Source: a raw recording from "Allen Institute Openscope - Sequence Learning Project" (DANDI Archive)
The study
Head-fixed mice on a running wheel passively watch three 2 s natural movie clips (A, B, C) while two-photon microscopy images four visual cortical areas at two depths each. Random-order sessions come before and after training on the fixed sequence A-B-C. The study asks whether cortical neurons come to predict a learned sequence, and whether this is common to several areas.

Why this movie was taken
One unselected excerpt of many recordings; it may be uneventful. Random-order session after three training sessions, 17 min in. Awake female mouse 688425, 149 days, Cux2-CreERT2;Camk2a-tTA;Ai93; anteromedial area (AM), 175 µm deep. GCaMP6f in upper-layer excitatory neurons brightens when a cell fires. Left: fluorescence, fixed contrast. Right: dF/F against each pixel's clip median, 0% black to +96% white, extra smoothing; constantly bright cells look dark there. Speckle is noise. 142 frames, about 0.42 s apart (4 raw frames averaged), 0 to 59.32 s; 1.19 µm pixels; motion-corrected by the authors; possibly rotated or mirrored. Stimuli change every 2 s, from 0.8 s: B, grey, A, C, C, A, grey, C, B, A, C, B, C, grey, C, C, A, B, grey, B, C, A, grey, B, B, C, grey, C, C, A (A before). Running: 11-16 cm/s until 30 s, 3-7 until 45 s, then 9-14.

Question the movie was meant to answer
Which cells change in brightness, when, and is there any relation to the clips, grey screen or running?

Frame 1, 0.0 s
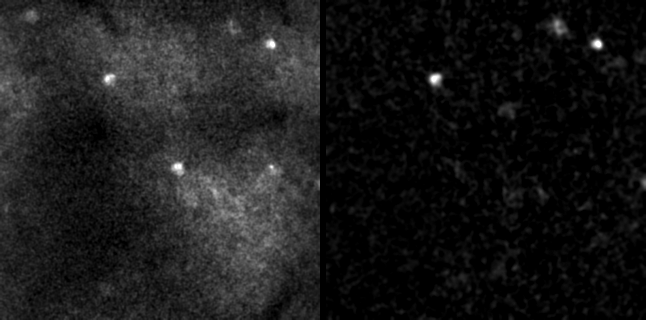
Layer 2/3 excitatory neurons of AM, a higher visual area, are being filmed through GCaMP6f, which brightens as calcium enters a spiking cell. In other work, AM combines visual input with signals related to locomotion and behavioural state, and upper-layer cells usually fire sparsely. A brief burst typically brightens the indicator quickly, then fades over roughly a second, so signals can spill from one 2 s clip into the next. The experiment asks whether cells that have experienced A-B-C repeatedly respond differently when the clips come in random order.

Right now the mouse is running and clip A is ending. Most of the population is quiet, but two well-separated somata, call them cells 1 and 2, are strongly above their own baselines, with cell 2 being the one that has a weaker active neighbour close by. Another source is faintly raised at the field's edge. By contrast, the bright soma between the two flanking patches of neuropil has almost no dF/F, so it is persistently bright, perhaps from high resting calcium, indicator overexpression or steady firing. The diffuse glow is mostly neuropil, and the darker areas are probably shadowed by vessels. A single frame cannot tell whether clip A, running or spontaneous firing drives the active cells.

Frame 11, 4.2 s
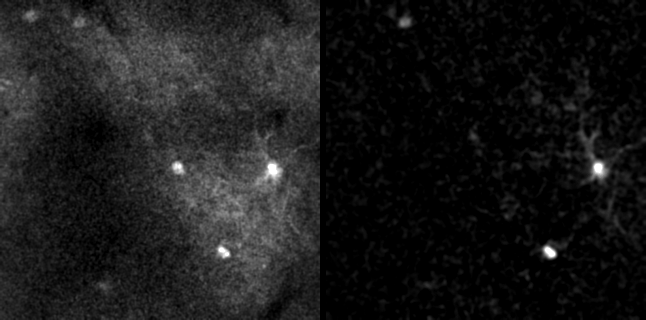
AM activity passes from one small set of neurons to another rather than rising across the population. Cells 1 and 2 are back near baseline by 0.8 s, so their bursts were brief. Two neighbouring sources near cell 2 follow in turn, peaking at 0.4 and 0.8 s; both are already rising before B starts (0.8 s), so late A is their likelier drive. Later in B, by 2.1 s, two separate somata fire; one stays raised at 2.9 s and fades by 3.4 s, and a third joins it at 2.5 s.

As B gives way to grey (2.8 s), a soma near the top edge begins to rise and flares at 3.4 s, while several distant cells rise weakly. By 4.2 s two more fire strongly. The brighter, call it cell 3, sits at a previously small bright spot and now reveals branching dendrites, probably because a strong burst back-propagated and opened dendritic calcium channels. Its partner, lower in the field and already active at 3.8 s, shows little beyond the soma.

Grey therefore does not silence AM. These could be offset responses to B, responses to grey, an internally generated signal or spontaneous firing; steady running alone does not explain the turnover. One presentation cannot separate these.

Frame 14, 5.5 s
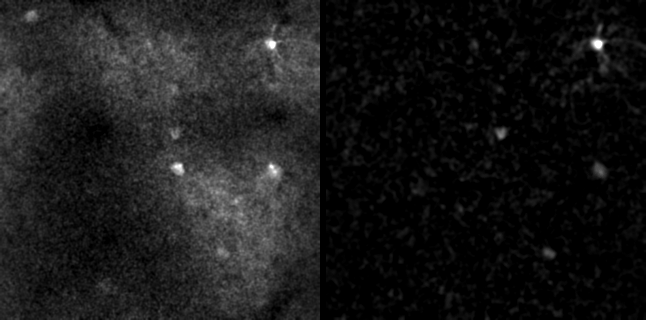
AM passes from grey-period activity to a different few neurons as clip A begins (4.8 s), while the strongest grey-period cells decline. Cell 3's dendrites have mostly faded by 4.6 s, but its soma stays bright and then declines through 5.5 s, as does its partner. That order fits one burst followed by calcium clearance: thin dendrites have more membrane per volume and probably clear faster, although their weaker signal also sinks into the noise sooner.

By 5.0 s, a soma above the persistently bright cell is active just after A's onset, and two others rise weakly and then fade. By 5.5 s cell 2, the same neuron that was active late in the previous A, fires hard enough to reveal several dendrites radiating from its soma, so cell 3 is not unique in this.

Cell 2 has now been active in both presentations of A and in neither B nor grey. That favours a response to A's content, but the first burst had begun before filming started, and two coincidences remain possible.

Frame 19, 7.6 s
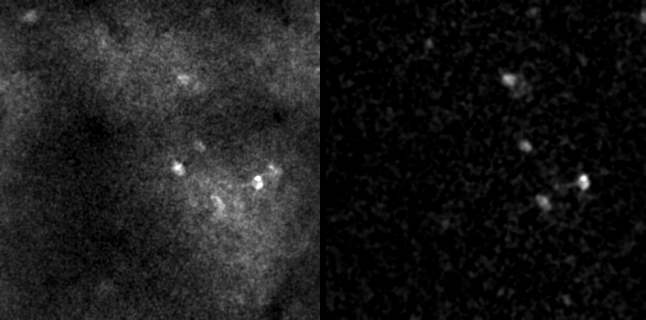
AM repeats much of its earlier A sequence, then hands activity to another small group as clip C begins (6.8 s). Cell 2 loses its dendritic signal by 5.9 s, but its soma stays bright before falling near baseline by 6.7 s, repeating cell 3's order of clearance. Cell 1 is active again at 5.9-6.3 s, followed by the source near cell 2 and the one at the field edge, which peak by 6.7 s. This is the order seen as the previous A ended, so successive moments of A probably drive different cells.

A weak source already present at 6.7 s strengthens by 7.2 s and then drops, so C cannot have started it. Other sources look better timed to C: two rise at 7.2 s and persist, and by 7.6 s a soma near the persistently bright cell appears while cell 5, a neighbour of cell 3, jumps from near baseline to the strongest signal, with a faint process beside it.

Several near-coincident onsets suggest shared drive, probably visual. Since training put B after A, a response to the unexpected C is also possible, and one presentation cannot separate these.

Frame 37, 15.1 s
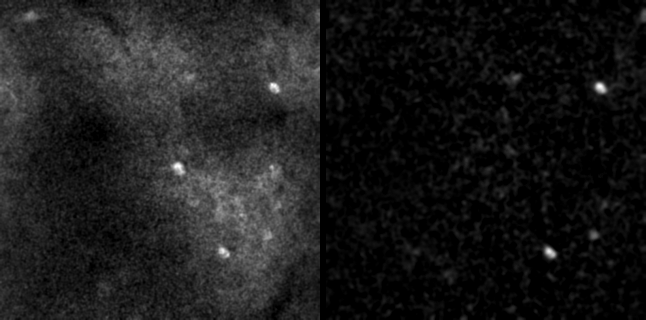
AM neurons now repeat with C, with A and with grey, the strongest evidence so far that the screen drives them. A soma between cells 2 and 3, call it the early-C soma, fires 0.5 s into the repeat of C (9.3 s). Cell 5 and its partner near the persistently bright cell are quiet again at 8.8 s, then active together by 9.7-10.1 s. The silence between means separate bursts, with no obvious adaptation in cell 5, although another of the first C's sources does not return.

A brings back its sequence: cell 2 with fine radiating processes at 11.4 s, cell 1 by 11.8-12.2 s, then the source near cell 2 and the edge source by 12.6-13.0 s. Different cells thus follow different moments of the clip.

The same top-edge soma and cell 3's former partner that fired in the first grey fire again in this one: call them cells 6 and 7. Cell 6 peaks 0.7 s into grey, whereas cell 7 builds to a peak at 14.7 s and is already falling as C begins. This grey follows A rather than B, so neither cell needs a particular clip to end. Cell 3 stays almost silent. By 15.1 s, 0.3 s into C, the early-C soma has jumped from baseline, fitting a response to C's onset. Steady running cannot explain these repeats.

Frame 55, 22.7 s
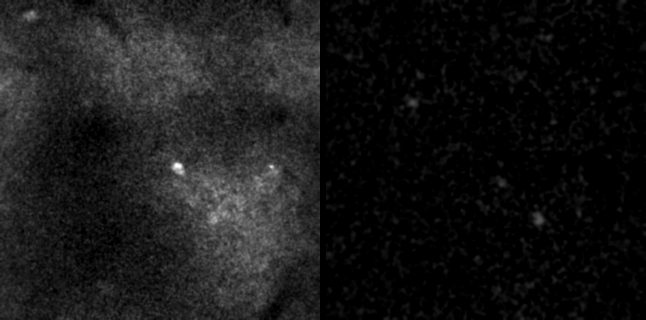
Clip C again recruits an overlapping set of AM neurons, in the same order. The early-C soma, a weaker upper source and one at the field edge are active 0.3 s into the third C (15.1 s) and fire again by 21.0-21.5 s in the fourth. Cell 5 and its partner follow, with cell 5 peaking at 16.0 and 21.9 s, 1.1-1.2 s into both clips. Weak sources recur only late, at about 16.4 and 22.3-22.7 s. Successive parts of the clip therefore probably drive different cells. Cell 7 does not return in the fourth C, as expected if its earlier burst belonged to grey.

Grey preceded the third C and A the fourth, which favours clip content over one particular transition, though neither followed the trained B.

B has its own succession: a left-edge soma fires 0.9 s into the clip (17.7 s), then an upper-middle pair at 18.5-18.9 s. Members of that pair also fired late in the first B, and A is only 0.1 s old at 18.9 s, so they probably reflect late B. A then recruits cell 2 again, peaking 1.0 s into the clip (19.8 s) but more weakly than before, and cell 1 barely responds. Response size therefore varies across trials despite steady running.

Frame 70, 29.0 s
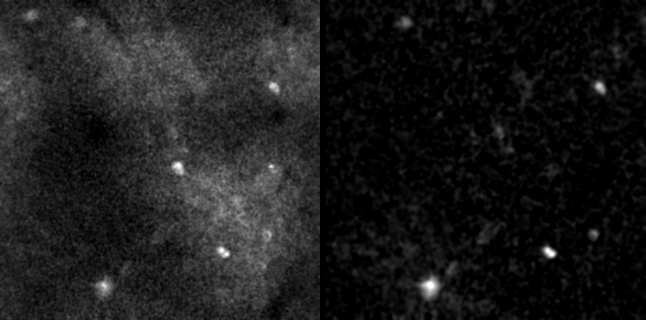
Clip C recruits its earlier AM neurons again, this time after B as in training, so their responses do not need C to be unexpected. B itself leaves activity sparse: the left-edge cell fires 0.8 s into the clip (23.6 s) and the upper-middle pair becomes active later, at 24.0-24.8 s, the phases seen in the previous B. The early-C soma is active 0.4 s into C (25.2 s), and cell 5 and its partner by 25.7-26.1 s. A weak late-C source reappears at 26.9 s.

Grey then brings back cells 6 and 7 for the third time. Cell 6 is strong by 27.3 s, while cell 7 builds more slowly to a peak at 28.6 s. This grey follows C, so these cells have now responded after B, A and C, which points to grey itself or a general response to clip offset.

By 29.0 s the early-C soma is active and a strong soma in the shadowed zone, weakly active in the first grey, appears with a faint process and surrounding haze that suggest dendritic or neuropil calcium. C is then only 0.2 s old, and the shadowed-zone soma was faintly raised at 28.6 s, so its burst may have begun in grey or with C. Steady running cannot explain this turnover.

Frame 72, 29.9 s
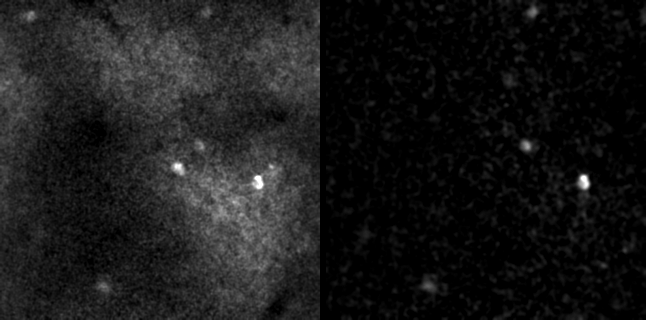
AM replaces its grey and early-C activity with neurons active later in the clip, in a changeover that again resembles other C presentations. The soma in the shadowed zone fades quickly and is only weakly raised by 29.9 s. Its process and surrounding haze are gone by 29.4 s, which fits a brief burst with faster loss of the dendritic or neuropil signal. Cells 6 and 7 and the early-C soma also drop, so their bursts have stopped and calcium is being cleared.

Cell 5's partner near the persistently bright cell rises at 29.4 s. Cell 5 is barely raised then, but dominates at 29.9 s, 1.1 s into C. The pair fired at nearly the same phase of the previous C, which followed B; this C follows grey. Cell 5 has now fired about 1 s into every C in the excerpt, so clip content explains it better than one particular transition. A weak soma near the top edge appears with them, as it has in each earlier C. Steady running cannot explain the exchange.

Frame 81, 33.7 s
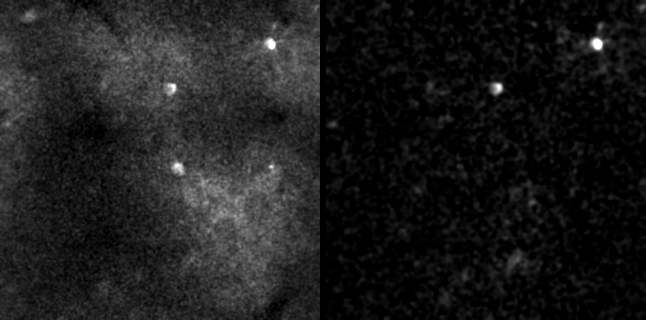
AM repeats its mid-to-late C sequence on consecutive presentations, even though the mouse slows sharply at about 30 s. Cell 5 and its partner fade by 30.3 s, are silent at 31.1 s, then fire together again at 32.0 s, about 1.1 s into the repeat as before. A top-edge soma also returns. Clip content is therefore a better explanation than fast running or one particular transition, and no adaptation is obvious in this pair, although the early-C soma barely responds to the repeat (31.1 s).

Another soma, within the neuropil patch beyond the persistently bright cell, is weakly active late in the first C (30.3 s) and fires strongly from 32.4 s in the second, as the pair fades. Not everything repeats: a left-side soma, a nearby process and an edge cell join only the second time.

By 33.7 s, 0.9 s into A, the C pair is quiet and two other somata fire strongly. One is cell 2, with a faint process, so A still recruits it at the same phase while the mouse runs slowly. The other belongs to the upper-middle pair that was active late in each B, so its preference for B is not exclusive.

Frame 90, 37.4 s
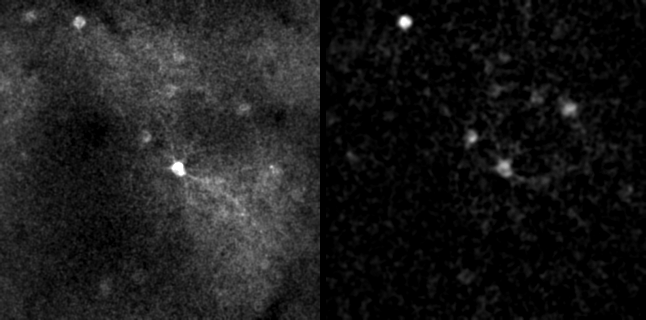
AM's A-driven cells fall quiet by B's start (34.9 s), and B then recruits its own succession of neurons. A few weak sources rise early in B (35.3 s), although one was already faintly active in A. By 36.2 s, 1.3 s into B, four separate somata are active, two of them strongly. The upper-middle pair, active late in each earlier B, is strong in both members by 36.6 s and fades sharply by 37.4 s. One member also fired in A at 33.7 s, so it prefers B rather than being exclusive to it.

Grey (from about 36.9 s) again brings in cell 6, which is raised at 37.0 s and strong at 37.4 s, as in all three previous greys. Its response survives slow running. A different cell also joins near cell 3.

At 37.4 s the persistently bright cell brightens further and suddenly reveals fine processes and one long branch, probably dendritic calcium from a burst. Its high baseline therefore leaves room to respond, and compresses its dF/F. Trained C is missing here, but cell 6 has also responded in grey after A and C, so its firing does not require that omission; the other events could be offset responses or spontaneous firing.

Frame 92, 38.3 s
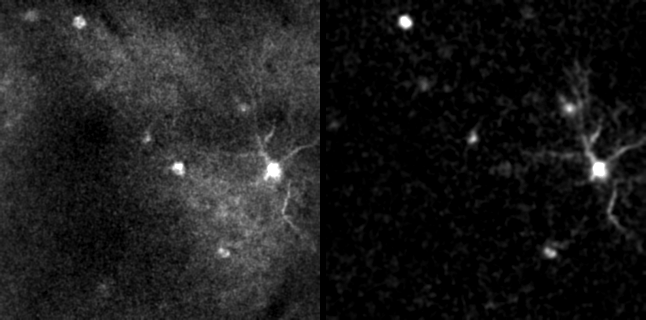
AM's late-grey activity becomes dominated by one neuron, very probably cell 3, because it sits at the same small bright spot. It is only weakly raised at 37.9 s, with short stubs beside its soma. One frame later its soma saturates and several dendrites light up, which fits an intense burst with back-propagating spikes opening dendritic calcium channels.

Its first burst, at 4.2 s, also came about 1.4 s into a grey period following B. The match now, despite much slower running, favours a delayed B-offset response or a signal tied to the missing C over locomotion. Grey after A or C brought no such burst, but two events could still be coincidence. Cell 5, its C-active neighbour, is a separate neuron.

The more regular grey response comes from cells 6 and 7. Cell 6 stays high near the top edge, and cell 7 joins below cell 3, as it has late in every previous grey regardless of the clip before. Meanwhile the persistently bright cell loses its branch by 37.9 s and is fading by 38.3 s.

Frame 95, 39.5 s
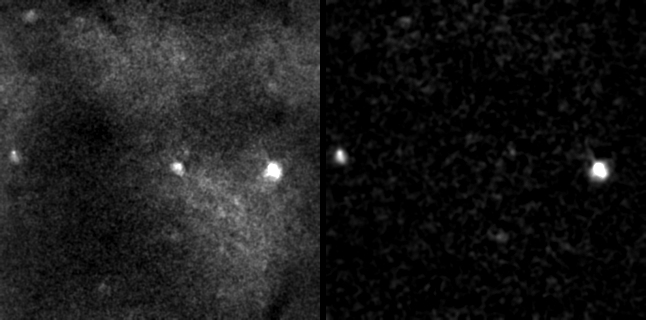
AM's late-grey group shuts down as B starts (38.9 s), leaving mainly cell 3's residual calcium and one new firing neuron. Cell 3's dendrites stay almost equally bright from 38.3 to 38.7 s, lose about a third of their signal by 39.1 s and are nearly gone by 39.5 s, while the soma stays saturated. Their decline therefore roughly coincides with B's onset, and a natural end to the burst cannot be told from an effect of the clip. The order again suggests faster clearance from thin dendrites, although display saturation hides the start of somatic decay and a few late spikes could also sustain it.

Cell 6 holds until 38.7 s, then drops sharply by 39.5 s, and cell 7 and the other cells around cell 3 fade too. Several weak sources appear at 39.1 s and mostly vanish a frame later; one of them has also fired just after B's onset before. By 39.5 s, 0.6-0.7 s into B, the left-edge soma fires strongly, as it did near this phase of earlier Bs, which makes a response to clip content likely.

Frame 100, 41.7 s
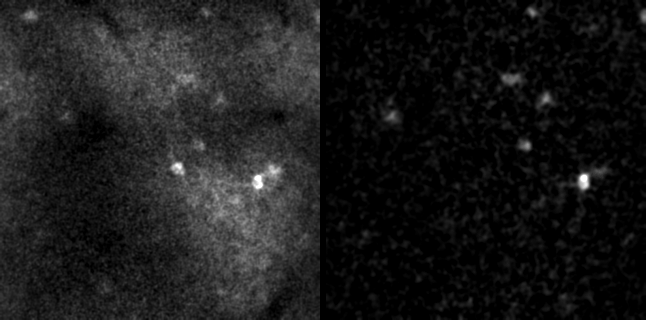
AM moves from a fading B response to a near-coincident C response, now in the trained B-to-C order. The left-edge soma is gone by 40.4 s, so its burst was brief, and the upper-middle pair is active late in B, more weakly than in the previous B. Cell 3 dims steadily through B and past C's onset (40.9 s), remaining faint by 41.2 s. This looks like calcium clearing slowly after a large load, though a few late spikes could prolong it.

At 41.7 s, 0.8-0.9 s into C, several separate somata brighten together. The strongest is cell 5, right beside cell 3, with its weaker partner near the persistently bright cell. The two neighbours are visible side by side, one fading and one rising, which confirms that they are different neurons.

The pair has now responded after A, grey, C and B, during both fast and slow running, which favours clip content. Following the trained B does not visibly enlarge cell 5's response: it is within the range of its earlier responses. Nothing here isolates a prediction signal.

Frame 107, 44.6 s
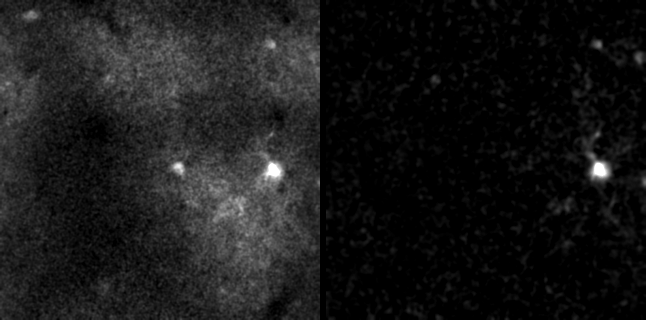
AM completes another mid-to-late C changeover, then A ends with a cell 3 burst that weakens my explanation of its grey-period firing. Cell 5 and its partner stay bright at 42.1 s and collapse by 42.5 s, when two somata in the lower neuropil patch fire, 1.6-1.7 s into C. One is probably the cell active late in the two previous Cs. A third nearby is active at 42.9-43.3 s; it also fired just after earlier A and B onsets, so it may respond to clip onset, although 42.9 s is too close to A's start to be sure.

Cell 2 fires strongly in A from 43.3 s, peaking 0.9-1.0 s into the clip (43.8 s), followed by cell 1 at 44.2 s; both then fade. This is the same order as in earlier As, and it appears here during slow running.

Cell 3 rises at 44.2 s and saturates by 44.6 s, with a branching process lighting up, as in its earlier strong bursts. It fires before grey begins (44.9 s), so its bursts need neither B's offset nor a missing C. Spontaneous bursting or broader visual drive now looks more plausible.

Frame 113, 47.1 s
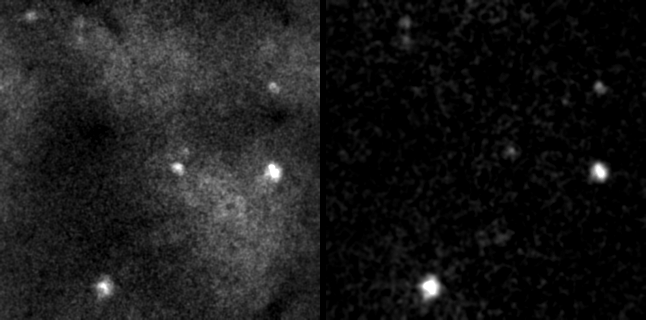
Cell 3 fires at least twice during this stretch, while grey recruits its regular cells for the fifth time. Cell 3's soma dims and its dendrites disappear by 45.0 s, but at 45.4 s, 0.5-0.6 s into grey, the soma saturates again and several dendrites relight in opposite directions. Calcium clearance alone cannot do that, so a second intense burst probably invaded the dendrites. They fade by 46.3 s while the soma stays bright into B, again the slower compartment. This burst follows A, further weakening a special link to B's offset. Running picks up at about 45 s, but cell 3's first burst came before that.

Cell 6 rises at 45.0 s, as grey starts, and peaks at 45.4 s, its dark centre consistent with GCaMP kept out of the nucleus; it fades, partly recovers at 46.7 s and drops. Cell 7 responds only weakly, later in grey (46.3 s).

The soma in the shadowed zone, with surrounding haze, jumps from baseline at 46.3 s to strong at 46.7 s, within one frame of B's onset. It is the soma seen at 29.0 s around the start of C. Both bursts came at the end of grey, so either late grey or the arrival of the next clip could drive it.

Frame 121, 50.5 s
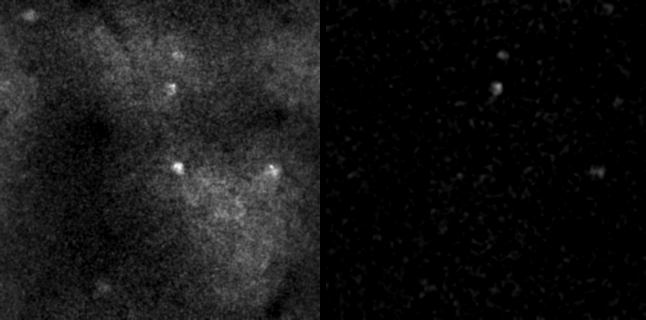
AM gives clear evidence for B-driven firing, with similar early and late responses in back-to-back presentations. The left-edge soma, quiet at 47.1 s, fires by 47.5 s, about 0.6 s into the first B, close to its phase in every earlier B. It is gone by 48.4 s, then fires again in the repeat, peaking at 49.6 s at least as strongly, so it shows no adaptation here.

Late in each B, the two upper-middle somata rise: one clearly and one faintly at 48.8 s, then both at 50.5 s, 1.6-1.7 s into the repeat. They are the pair seen late in earlier Bs, so different cells again follow different moments of a clip.

The shadowed-zone soma decays steadily through both clips, consistent with calcium clearing after its earlier burst. Cell 3 also declines, except for a modest soma-only rebound at 49.2 s that suggests a few extra spikes. B's repeat replaces the trained C, yet no strong burst marks the substitution.

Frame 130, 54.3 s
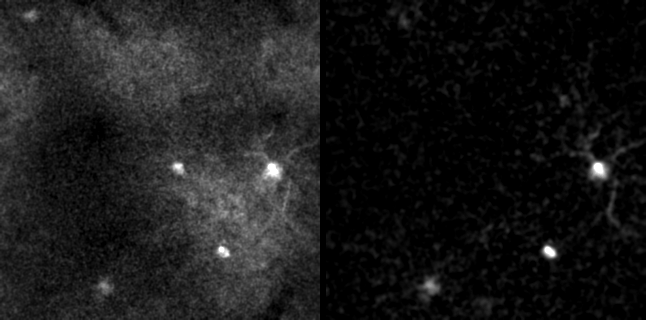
AM replays its C sequence, then changes over to grey activity that ends with a cell 3 burst. The early-C soma and an upper companion fire 0.4-0.5 s into C (51.3 s). By 51.7 s they are fading and the familiar C pair is active: cell 5, with a faint process, and its weaker partner near the persistently bright cell. Both hold at 52.2 s and are gone by 53.0 s, so this clip-locked response recurs in the trained B-C order.

Grey brings back cells 6 and 7, both strong by 53.4 s. They have now been active in all six greys, two following each clip, which makes them the most reliable grey-related cells in view; grey itself or any clip's offset could drive them. Cell 6 fades while cell 7 stays strong.

At 54.3 s cell 3 jumps from baseline to saturation with branching dendrites, while cell 5 is silent, again showing two separate neurons. This is its third burst about 1.5 s into grey, now after C, so B is not required. A late-grey preference regains support, though cell 3 skipped other greys and fired during A. The hazy shadowed-zone soma also brightens clearly before C starts, so it can fire without C.

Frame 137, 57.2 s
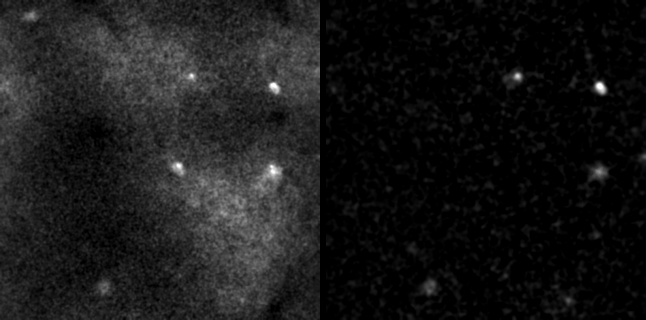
Two AM neurons drive their late-grey bursts to a peak, then C takes over with its usual cells. By 54.7 s cell 3's dendrites extend further, and the shadowed-zone soma saturates with faint radiating processes, the clearest sign yet that its haze is partly dendritic calcium. Its rise began before C (54.9 s). It has now burst near the end of three of six greys, although the other two bursts rose within a frame of the next clip's onset. Both cells largely lose their processes by 55.1 s, while their somata decay through 57.2 s, again consistent with slower somatic clearance. Cell 7 stays strong to the end of grey and then declines.

The early-C soma fires 0.2-0.3 s into C (55.1 s), disappears by 56.4 s, and fires again 0.3-0.4 s into the repeat (57.2 s) with the upper companion seen in the previous C. The silence between means separate bursts, and no adaptation is obvious. Between them the familiar C pair responds on schedule, peaking together at 56.0 s, 1.1 s into the clip. Cell 5's response is clear but slightly below its earlier range, a small change that trial variability could explain.

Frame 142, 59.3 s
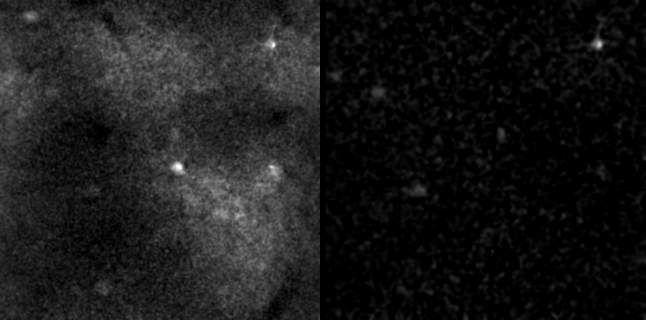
AM repeats its C sequence in this final C and then goes nearly silent before A's cells begin. The early-C soma drops sharply by 57.6 s, as the familiar C pair switches on: cell 5 beside cell 3 and its weaker partner near the persistently bright cell. Both hold to 58.1 s, about 1.2 s into the clip. Cell 5 then falls within a frame while its partner fades, and different small sources are active late in C. The pair has now fired in all eleven Cs, following A, grey, B and C, so clip content remains its best explanation.

Cell 3 and the shadowed-zone soma decay almost to baseline without a strong rebound, so C sustains neither. By 59.3 s, 0.4-0.5 s into A, cell 2 fires with a fine process, as it has in every A in the excerpt.

Overall, small groups follow particular moments of A, B and C, cells 6 and 7 follow grey, and cell 3 bursts less predictably, mostly in grey. Running explains little of this turnover, and no prediction signal can be isolated from this excerpt alone.

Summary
Layer 2/3 excitatory neurons in AM fire in brief bursts that GCaMP6f reports as calcium entry. Activity passes between small, recurring sets of cells while most of the population stays quiet. Each clip has reliable cells at fixed phases. Cell 5, beside cell 3, and its partner near the persistently bright cell fire about 1 s into all eleven Cs. Cell 2 fires about 1 s into all seven As, usually followed by cell 1. In all seven Bs a left-edge soma fires at 0.6-0.9 s and an upper-middle pair later, though one of that pair also fired in A (33.7 s).

Grey has its own cells. Cell 6 peaks early and cell 7 usually later in all six greys, after every clip type. Cell 3 is less regular: it bursts in grey at 4.2, 38.3, 45.4 and 54.3 s, and at 44.6 s just before it. Strong bursts light dendrites, whose signal fades before the soma's. This probably reflects faster clearance, though weak dendritic signal sinks into noise sooner and display saturation hides early somatic decay.

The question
Largely answered for clips and grey. Recurring neurons follow particular moments of A, B, C or grey, and the repeats are better matched to the stimulus than expected from shuffled stimulus order. Cells 6 and 7 cannot distinguish a response to grey from one to any clip's offset.

Running explains little of the turnover. Cell 5's peaks were 75-89% dF/F before the slowdown at 30 s, 78-82% during it and 68-73% after, so size does not track speed; it drifts slightly downward. Other work finds mixed running effects, on average negative in AM during visual stimulation (PMC8967903), which one minute in few cells cannot test.

Prediction cannot be judged. Cell 5's response to C after the trained B (73-78%) was no larger than after A, C or grey (68-89%), but there were only three such trials, sampled every 0.42 s, and no pre-training comparison.

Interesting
1. Cells 6 and 7 divide grey between early and late phases, after A, B and C alike. They could signal a blank screen, clip offset or the time since offset; a visual response is likely, its type a guess. In other work, visual-cortical firing ramps between images without a time-locked omission response (PMC12094227). Varying grey duration and luminance would separate these.

2. The shadowed-zone soma burst near the end of three of six greys (29.0, 46.7, 54.3 s). Only the last clearly began before the next clip, so anticipation is weakly supported.

3. Cell 3's dendrites relit at 45.4 s, so calcium entered them again. Back-propagating spikes are likely, but local dendritic spikes could contribute. Faster dendritic imaging with somatic recording would test it.

4. The persistently bright cell brightened further at 37.4 s, revealing a long branch, so it still responds despite its high baseline. The response is clear, the cause of the baseline unknown. Cell-attached recording and a calcium-insensitive reference fluorophore could distinguish firing from overexpression.

